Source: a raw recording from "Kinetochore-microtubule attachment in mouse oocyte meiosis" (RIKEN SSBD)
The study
The authors ask how the stability of kinetochore-microtubule attachments is regulated in space and time during meiosis I in mouse oocytes, including the part played by Aurora B and C kinases.

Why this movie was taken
It is one of a set of recordings of oocytes expressing an H2B-tagged (chromatin-targeted) FRET sensor of Aurora B/C activity. The archive says 500 nM AZD1152, an Aurora kinase inhibitor, was added 1.5 h after nuclear envelope breakdown. The frame of addition is not recorded, and the set may include untreated controls, so this oocyte's treatment is uncertain. Left: confocal fluorescence, maximum projection of 5 planes 5 µm apart; green is the donor channel, magenta the acceptor. They are scaled separately, so hue is not a calibrated ratio. Right: transmitted light, middle plane. Field 30 µm, 0.119 µm per pixel; 47 frames about 5.03 min apart, 0 to 231.3 min from the start of recording. The starting stage is not recorded. Images are smoothed, contrast is fixed, and bleaching is uncorrected. Whole-field jumps are probably microscope re-centring.

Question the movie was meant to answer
Does the sensor's donor and acceptor signal on the chromosomes change over the recording, and how do the chromosomes' arrangement and shape behave meanwhile?

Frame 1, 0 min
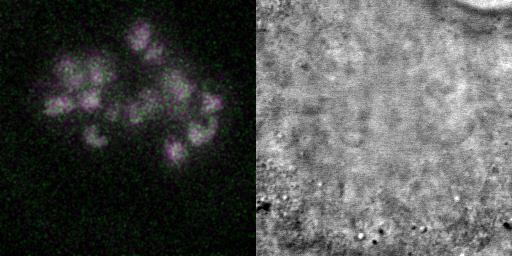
This is a mouse oocyte in meiosis I, which normally carries 20 bivalents, each a pair of homologous chromosomes held together by crossovers and sister cohesion. After nuclear envelope breakdown, a spindle without centrioles assembles around them, and kinetochores make and correct microtubule attachments over several hours until the bivalents align. Aurora B and C phosphorylate kinetochore proteins and so weaken microtubule binding, which lets wrong attachments be released. Here H2B holds a substrate for these kinases along the chromatin. In related Aurora B sensors, phosphorylation lowers FRET, so inhibition by AZD1152 should raise acceptor emission relative to donor. Whether this oocyte receives the drug is uncertain.

The bivalents are condensed but not aligned: a dozen or so separable clumps, one of them bent into a V, are scattered over about 20 µm, with dimmer ones probably overlapping or out of focus. Neither a nuclear boundary nor a nucleolus is evident in transmitted light, and the chromosomes lie in granule-poor cytoplasm with vesicles further out. This fits prometaphase I after envelope breakdown, probably with a spindle forming, although microtubules are unlabelled. Donor and acceptor both mark the chromosomes, setting the baseline, but their separate scaling means this frame cannot tell how active the kinases are.

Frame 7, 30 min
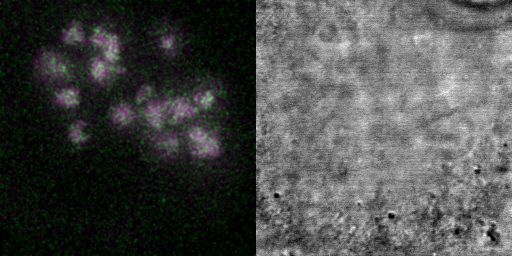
The bivalents are still in prometaphase I and are being reshuffled without aligning. They gradually sort into two loose groups with a chromosome-poor gap between them, while one bivalent stays alone and the set still spans about 20 µm. Two neighbouring clumps part from about 2 to 7 µm as one joins the nearer group. On the far side, a previously isolated clump comes to lie beside others. Because neighbours move in different directions, this is more than oocyte drift or re-centring. Probably, early spindle microtubules and motors are moving individual bivalents through short-lived or lateral attachments, although overlap in the projection hides some paths.

This does not look like anaphase: both groups are irregular, and the V-shaped bivalent remains bent and intact, with no chromosomes seen splitting into homologs. From 20 min the acceptor signal on the chromosomes is only about 3% higher relative to donor than in the first 15 min. That is barely above the scatter between time points, so it does not yet show that Aurora B/C activity has changed.

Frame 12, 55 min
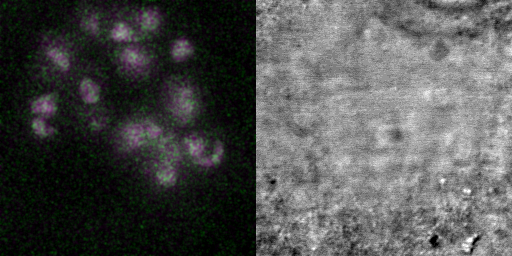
The bivalents are still in prometaphase I, and they have rearranged from two groups into a loose, irregular ring. The gap between the groups first closed, leaving a slanting band by about 40 to 45 min. Over the next 10 min, bivalents spread out around a chromosome-poor centre roughly 8 to 10 µm across. Some from the larger group now line the side below the formerly lone bivalent, which hardly moved itself but has become part of the rim. The two-group sorting I described at 30 min was therefore transient.

In other mouse oocytes, chromosomes congress along the surface of the early round spindle toward the rim of the future equator and form a prometaphase belt before bivalents are stretched and biorient [PMC12457643]. A similar process may be happening here, with unlabelled microtubules filling the centre. Tilting of the whole set could also open a band into a ring in projection.

No metaphase plate or homolog separation is visible. From 40 to 55 min the acceptor signal on the chromosomes stays about 5 to 6% higher relative to donor than at the start. Weaker sensor phosphorylation would raise it this way, but so would faster bleaching of the donor, so kinase activity cannot be read from this alone.

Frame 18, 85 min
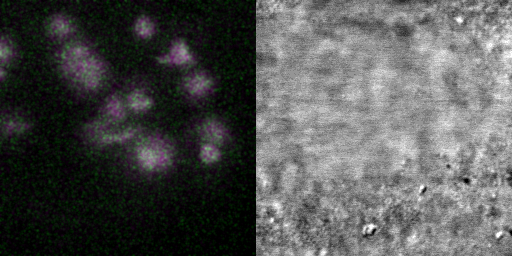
The bivalents remain in prometaphase I and are still being moved individually, so the ring seen at 55 min does not mature into an ordered belt. By 70 min they border two smaller chromosome-poor gaps. By 75 min those farthest from the main set have moved outward while a large clump near them stays almost still, so the move is not just oocyte drift. The set widens from about 23 to at least 27 µm, with some bivalents now cut by the field edge. This weakens my belt interpretation, although tilt could also reshape the ring.

Several chromosome clumps now look stretched: from 70 min some taper to points, and at 85 min one has a thin projection. Mouse chromosomes are telocentric, so forces at kinetochores near their ends could draw them out this way, probably through attachments that are still changing. Overlapping neighbours could mimic some of these shapes.

No plate or homolog separation is visible. The acceptor signal keeps creeping up relative to donor, to about 8% above the start at 70 to 85 min. This is the direction expected if Aurora B/C phosphorylation falls, but it is a gradual drift that donor bleaching could also produce, so inhibition cannot be inferred.

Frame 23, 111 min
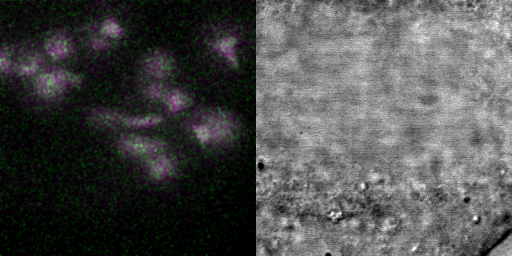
The bivalents are still in prometaphase I, and they keep changing neighbours without forming a plate. One dim bivalent that lay alone at the edge of the set moves steadily inward by roughly 10 µm, while the nearby large group stays put or shifts slightly the other way, so oocyte drift cannot explain the whole move. On the opposite side, two bivalents separate and then come back together until they overlap in projection. The set still spans about 28 µm. This is probably motors and changing microtubule attachments moving bivalents one by one, although the microtubules are unlabelled.

Stretching is now more persistent. A narrow rod 4 to 5 µm long stays visible near the middle, and the outlying clump draws out a pointed tail from 101 min. This fits pulling at kinetochores, possibly from both sides of the rod. The 9 µm line at 111 min may be that rod meeting the incoming bivalent end to end, so it is not evidence of homologs separating.

The acceptor signal relative to donor reaches its highest level, about 11 to 13% above the start at 91 to 106 min, then about 10% at 111 min. The donor is about 10% dimmer than at the start while the acceptor is unchanged. Less Aurora B/C phosphorylation would fit this, but so would selective donor bleaching.

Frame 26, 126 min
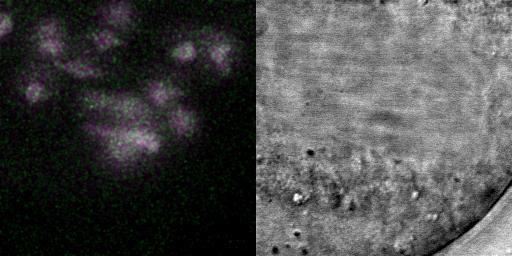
The bivalents remain in prometaphase I, still trading neighbours, with local gathering on one side but no plate. The oocyte itself shifts about 4 µm, as its cortex and vesicles show, so only movements relative to this count. Against that drift, one bivalent appears to jump 3 to 4 µm between 116 and 121 min and then settles near the outlying clump, halving their separation. On the other side, a bright pair moves further than the drift and overlaps a diffuse clump. Such uneven, quick moves suggest motors and microtubules gripping and releasing individual bivalents, though crossing paths leave some identities uncertain.

By 116 min the 9 µm line is again a rod of about 5 µm, with blurred chromatin beside it, supporting a chance end-to-end meeting. The rod then blurs, probably by defocus or overlap, while another bivalent stays spindle-shaped at 121 and 126 min, consistent with tension.

The acceptor signal relative to donor stays about 7 to 10% above its starting level, with no further rise. Alignment normally takes hours, so its absence does not reveal treatment.

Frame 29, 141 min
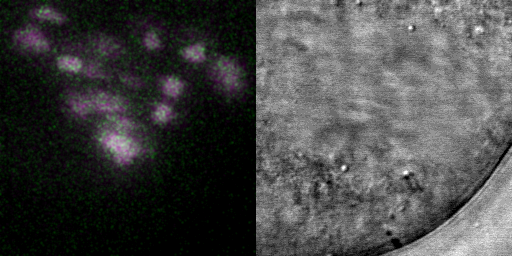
The bivalents remain in prometaphase I, still rearranged one by one, and the diffuse lower group gathers into a compact, brighter mass with no plate. That mass hardly shifts while a bivalent that lay alone on the far side moves about 5 µm inward and appears to join the central band, so oocyte drift cannot account for the approach. Between 136 and 141 min, one of two neighbouring bivalents beside the mass also moves 1 to 2 µm inward. This inward traffic probably reflects kinetochore motors and microtubules drawing in stragglers, but bivalents remain scattered over about 27 µm.

The outlying bivalent now lies several micrometres closer to the cortex, partly because the cortex itself shifts inward in the field. Oocyte tilt or refocusing could explain this, so I would not call it spindle migration.

Donor and acceptor brighten together in the compacted mass, as overlap or better focus would produce. Over all the chromosomes the acceptor stays about 9 to 10% higher relative to donor than at the start, a plateau that neither proves nor excludes kinase inhibition.

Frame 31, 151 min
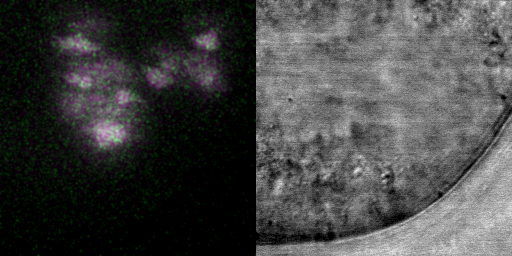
The bivalents are still in prometaphase I, but the set is now drawing together: its width falls from about 27 to 24 to 20 µm in 10 min. Both sides contribute. The clumps on the far left close in by roughly 5 µm and the outlying right-hand clump by about 3 µm, while the bright lower mass moves only 1 to 2 µm, so oocyte drift cannot explain the narrowing. One of the two neighbouring bivalents leaves its partner and reaches the edge of the main group, whereas the partner stays behind with the smaller group. This extends the inward traffic I noted at 141 min and probably reflects kinetochore motors and microtubules gathering stragglers onto a spindle. The cortex and vesicle pattern also change and several bivalents blur, so tilt or refocusing may account for part of the narrowing.

Two unequal groups remain, with no plate and no visible homolog separation. The acceptor signal relative to donor falls from about 10% above its starting level at 141 min to about 5% at 151 min. Donor bleaching alone would not reverse in this way, but tighter packing and a focus change come at the same time, so this cannot be read as kinase activity returning.

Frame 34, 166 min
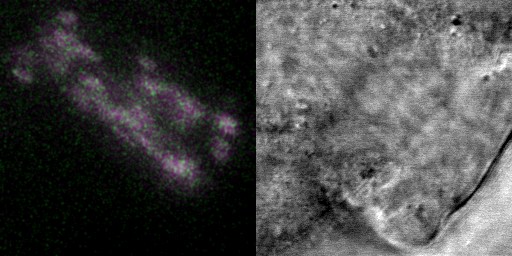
The oocyte has probably left prometaphase I and entered anaphase I with first polar body extrusion, without visibly forming a metaphase plate. By 161 min the cortex indents on one side; by 166 min it bulges outward, with a second fold opposite. Meanwhile, chromatin draws out along an axis toward the bulge: at 156 min the lower mass lengthens and a strand links both groups, then by 166 min two roughly parallel tracts appear, the longer about 18 µm.

Anaphase spindle forces are probably stretching misaligned bivalents or dragging homologs that lag or remain attached toward opposite poles. Chromatin extends from the oocyte into the bulge rather than forming two clean sets. Overlap could mimic continuous strands, so homolog separation is not proven.

The narrowing at 151 min now looks less like gathering toward a plate, and alignment probably failed rather than merely needing more time. Mouse oocytes with inhibited Aurora kinases show misaligned chromosomes and can bypass the spindle checkpoint [PMC3937256], so this behaviour fits inhibition. The acceptor-to-donor level stays 5 to 10% above its start with no clear step at division, so the sensor does not settle the treatment.

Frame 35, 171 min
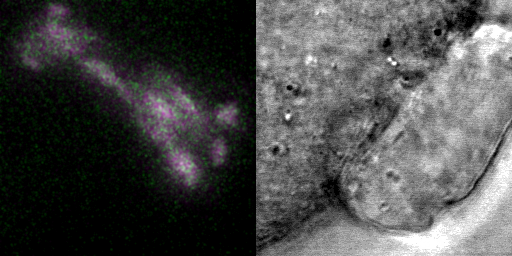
The oocyte is now partitioning into a first polar body, and the furrow is closing around chromatin that has not cleared it. The bulge has become a smooth-edged lobe of granule-poor cytoplasm, with deep clefts at both ends of its base and a faint boundary between them toward the granular oocyte. Refocusing may sharpen that boundary, so I cannot say the membrane is closed.

The two parallel tracts seen at 166 min have given way to a dumbbell: one mass in the oocyte and a larger one in the lobe, joined by a neck about 2 µm wide that reaches the boundary. The overall span hardly changes, so the chromatin is being gathered sideways rather than pulled further apart. Actomyosin constriction probably squeezes the midzone, trapping stretched or unseparated bivalents as a bridge. This strengthens the reading of division with failed segregation, although overlap could still mimic continuity.

Donor and acceptor remain mixed, with no sign of altered kinase activity.

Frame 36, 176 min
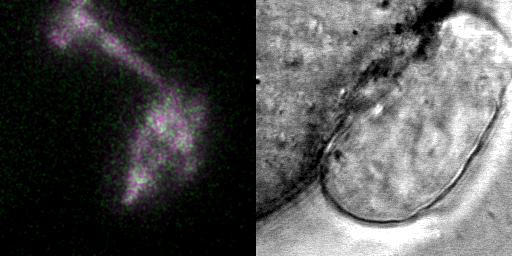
The oocyte is pinching the polar body off more tightly while chromatin still spans the division site. The lobe's outline smooths into an oval, and near one cleft the membranes now show as paired lines running inward between lobe and oocyte, as expected if the furrow is deepening. Sharper focus may contribute, and closure is unproven where the chromatin crosses.

The neck becomes a straighter bridge, lengthening from about 8 to 12 µm without obvious thinning from roughly 2 µm. It now crosses the boundary instead of just reaching it, and the lobe mass lies further from the oocyte mass. This probably reflects anaphase spindle elongation stretching unseparated bivalents or trailing chromosome arms, with some chromatin also paid out from the masses. The two small outlying clumps in the lobe are no longer distinct, having joined the main mass or left focus.

A continuous bridge after this extension makes chance overlap less likely. Donor and acceptor remain mixed along it, giving no clear sign of changed Aurora B/C activity.

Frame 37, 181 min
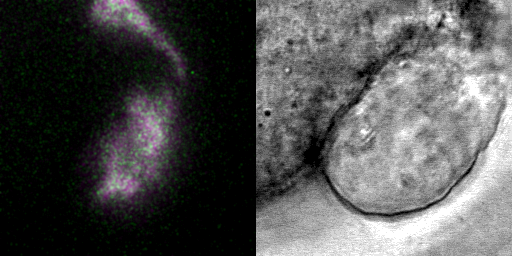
The oocyte and polar body are still joined by chromatin, but the bridge is no longer pulled straight. It now bows where it enters the lobe and tapers from a thick base in the oocyte mass to a faint tip about 1 µm wide. Only haze spans the last 4 µm or so to the lobe mass. The bridge may be breaking or thinning near its lobe end, though its continuation may simply have left the focal planes, so severing is not shown.

The two masses have moved several micrometres in opposite directions along the division boundary, while the cleft nearest the lobe mass hardly shifts. Drift therefore cannot explain the bend; the polar body has probably turned or rounded against the oocyte, or spindle tension has fallen. The boundary now looks more continuous and rounded, consistent with further furrow ingression, but closure where chromatin crosses remains unproven.

The lobe mass is more compact, with no resolvable homologs. Donor and acceptor remain mixed, giving no readable change in Aurora B/C activity.

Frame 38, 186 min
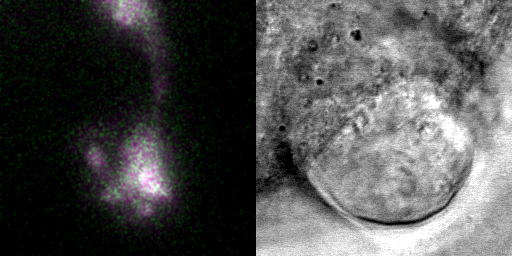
The polar body is rounding up while chromatin still links it to the oocyte, with no sign of the bridge recoiling. The lobe's long axis shortens from roughly 23 to 19 µm while its width hardly changes, as cortical tension would produce in a nearly separated cell, though tilt or refocusing could contribute. The division boundary also looks less sharp, so closure remains unproven.

The bridge swings back into line with the lobe mass. It is still about 2 µm wide but dim and blurred, and faint signal now covers most of the last 3 µm to that mass. The possible break I raised at 181 min is therefore less likely, and lobe rotation or defocus explains the bend better.

In the lobe, the chromatin redistributes into a brighter main mass, leaving a clump about 2 µm wide some 6 µm away. Probably the chromosomes are clustering unevenly as the anaphase spindle reorganises, but individual homologs cannot be identified. Donor and acceptor remain mixed, so kinase activity still cannot be read.

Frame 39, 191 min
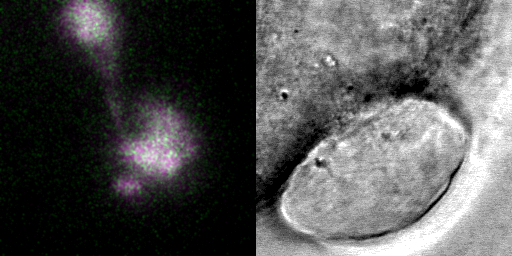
The polar body now looks like an almost separate cell, although a chromatin bridge still runs toward the oocyte. A smooth, sharp outline surrounds the lobe, including the side facing the granular oocyte. Deeper furrow ingression or better focus could explain this, and closure remains unproven where the bridge crosses. The lobe is again about 23 µm long, so the rounding I described at 186 min was probably mostly tilt or refocusing.

The bridge is straighter and narrows from a broad base at the oocyte mass to a faint strand about 1 µm wide near the boundary. Constriction around trapped chromatin probably contributes to this, but no clear break or recoil is seen. The main lobe mass lies closer to the boundary while the oocyte shifts sideways, so drift alone cannot explain the change; chromatin may be sliding back or the lobe turning.

A small clump remains apart from the lobe mass, consistent with uneven chromosome gathering. Donor and acceptor stay mixed, with no readable change in kinase activity.

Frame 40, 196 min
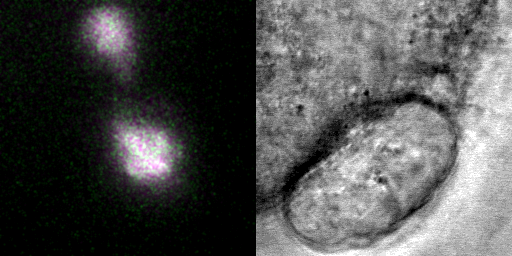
The chromatin link between oocyte and polar body is now very faint but still detectable, so the two have not clearly been cut apart. The oocyte mass ends in a blunt tail that fades before the division boundary. Across the next 3 to 4 µm, a weak signal remains at about the level the strand had at its faintest at 191 min, and several times above the haze around the free sides of either mass. Furrow constriction has probably thinned the trapped chromatin, or part of it lies between the widely spaced planes. The lobe's edge and interior show a clear focus change, so abscission can be neither shown nor excluded.

The oocyte mass moves about 2 µm with nearby vesicles, so that shift is mostly drift. The lobe chromatin becomes a single compact, brighter mass roughly 7 µm across, and the separate clump is no longer visible; it has probably been gathered in, although overlap or defocus could hide it. Donor and acceptor brighten together there, giving no readable change in Aurora B/C activity.

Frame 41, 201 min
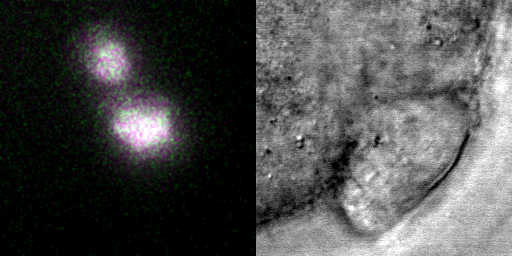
The chromatin in the oocyte and in the polar body comes closer together instead of springing apart, as linked masses would if the division were starting to reverse. The two masses move several micrometres in opposite directions, cutting their centre spacing from about 16 to 9 or 10 µm, so drift alone cannot explain it. The oocyte mass also loses its blunt tail and becomes a rounded, blurred patch. Signal in the narrow gap is about twice what the blurred edges of the two masses would give, so chromatin probably still joins them.

Relaxing spindle tension or a shortening bridge could draw them together. The lobe also shortens to about 20 µm, and its inner boundary, continuous at 196 min, is no longer clear where the chromatin crosses. That could be a furrow beginning to open. However, the vesicle pattern changes completely, so tilt or refocusing could also foreshorten the division axis and blur the boundary.

The lobe chromatin stays in one compact mass and brightens slightly in both donor and acceptor, as tighter packing or overlap would produce, with no readable Aurora B/C change.

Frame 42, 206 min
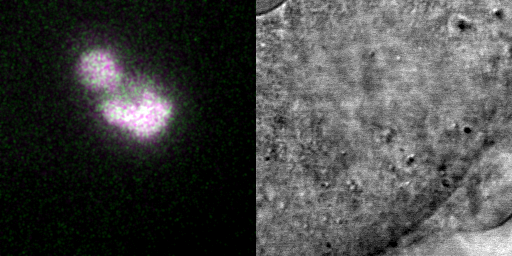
The polar-body-sized lobe is no longer beside the chromatin, which probably now lies back within the oocyte's outline as the extrusion regresses. The two chromatin masses draw closer again, to about 7 µm between centres, and meet in projection. In the middle plane, granular oocyte cytoplasm now lies where the lobe was. The former lobe mass sits about 10 µm inside the cortex, while a clear lobe without visible chromatin remains beyond the cortex near the field edge. The chromatin shifts only 1 to 2 µm in the field, but re-centring may follow it, so the oocyte and lobe have moved relative to the chromatin.

Mouse oocytes with disrupted Aurora B/C function, by mutant kinase, can start to extrude a polar body, fail cytokinesis and retract it, a phenotype likened to that seen with AZD1152 [PMC3937256]. A turn of the oocyte or a change of focus that puts the lobe chromatin above or below the oocyte would look similar, and one transmitted plane cannot exclude it.

The former lobe mass changes from a compact oval to a lopsided, bean-like shape, as rotation or loosening of unevenly gathered chromosomes would produce. Donor and acceptor stay mixed, with no readable kinase change.

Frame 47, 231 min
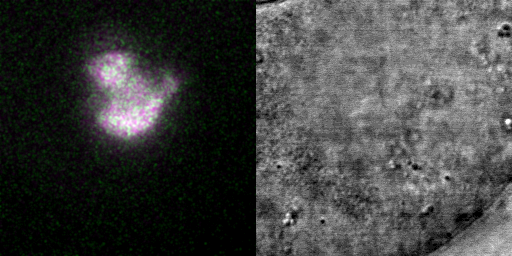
The two chromatin masses do not move apart again. They end as one continuous patch in projection, so there is still no sign of clean homolog segregation. Their spacing falls from about 7 to about 6 µm by 211 min, then holds as the line joining them turns. From 216 min the larger mass opens from a bean into a crescent facing the smaller one, with haze between them. By 226 min a dim, pointed arm extends from one end, and it persists at 231 min. Remaining microtubules are probably spreading unevenly held chromosomes, perhaps as a new spindle assembles, although rotation could also expose this shape.

The clear lobe seen at 206 min is absent from 211 min onward, and the middle plane shows a smooth cortex with no furrow, with the chromatin lying well inside it. Polar body regression is therefore the likelier reading and fits failed Aurora-dependent cytokinesis, with trapped chromatin as another possible cause; an out-of-plane polar body remains possible.

Both channels dim slightly by 211 min and then stay nearly level. Across the recording, acceptor relative to donor rose by about 10% up to about 95 to 105 min, stayed near that level until 141 min, and fell to about 3 to 5% above its start in the last 20 min. That shift is real in the signal, but donor bleaching, packing and kinase activity cannot be told apart from it, so treatment cannot be judged.

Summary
In meiosis I, the oocyte spindle must grip both kinetochore sets of each bivalent, correct wrong attachments with Aurora B/C, align the bivalents, and then separate the homologs into oocyte and polar body. Here the bivalents begin condensed and scattered (0 min). Up to about 141 min they keep changing neighbours, passing through two groups (30 min) and a loose ring (55 min), while some stretch into rods or points (85-126 min). Unlabelled microtubules and motors probably drive these moves. No plate forms.

The set narrows by 151 min. By 161-166 min the cortex deforms and chromatin draws out toward a bulge, so the oocyte probably enters anaphase with unaligned bivalents. From 171 to 191 min a polar-body-like lobe pinches while a chromatin bridge spans its base. The bridge is very faint but still detectable at 196 min, and from 201 min the two masses approach and then merge in projection. At 206 min the chromatin lies about 10 µm inside the cortex, and by 231 min no lobe is seen. The polar body probably regressed, although oocyte rotation could look similar.

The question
The movie answers partly. Donor and acceptor both mark the chromatin throughout, and a modest, sustained relative shift is present. Acceptor relative to donor rises gradually to about 10 to 13% above its starting level by 91-106 min, stays near 10% until 141 min, drops to about 5% at 151 min, and ends 3 to 5% above the start. The rise has the direction expected if Aurora B/C phosphorylation falls. But the donor dims while the acceptor stays level, as donor bleaching would also give, and packing and focus change during the later fall. Three other oocytes of the set show a comparable rise and partial fall (noisier in one) and none is a clear control, so the shift does not show whether or when AZD1152 acted.

Chromosome behaviour is clearer: scattered bivalents (0, 111 min) never form a visible plate, then become a dumbbell with a bridge (171, 191 min) and end as one continuous patch in projection (231 min). All three other oocytes also end without two separate chromatin sets, and in one a polar-body-like lobe forms and disappears in profile. Misaligned chromosomes and failed cytokinesis are reported in mouse oocytes given high concentrations of AZD1152 [PMC3937256], so inhibition fits, but without a known untreated oocyte the cause is not established.

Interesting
1. The oocyte seems to start division without alignment (151-171 min), perhaps because its spindle checkpoint is silenced. A single bivalent can keep the checkpoint active in mouse oocytes [PMC3220673], and a high dose of an Aurora inhibitor bypasses it [PMC3937256]. I am fairly confident about division and moderately about misalignment, given sparse planes. Imaging kinetochores, Mad2 and securin in treated and control oocytes would test this.

2. Chromatin bridges the division site and lengthens from about 8 to 12 µm by 176 min. Unresolved crossovers, retained arm cohesion or merotelic attachments could cause this. I am fairly sure a bridge exists, but not of its cause. Labelled centromeres, Rec8 staining and cold-stable microtubules would separate these possibilities.

3. The masses approach from about 16 to 6 µm (196-216 min) while the lobe disappears from view. The polar body probably regresses, through impaired Aurora-dependent cytokinesis or trapped chromatin; oocytes with disrupted Aurora B/C function retract polar bodies they have begun to extrude [PMC3937256]. My confidence is moderate because rotation is not excluded. Whole-oocyte membrane and chromatin stacks would show regression, and cutting the bridge by laser would test whether it is the cause.

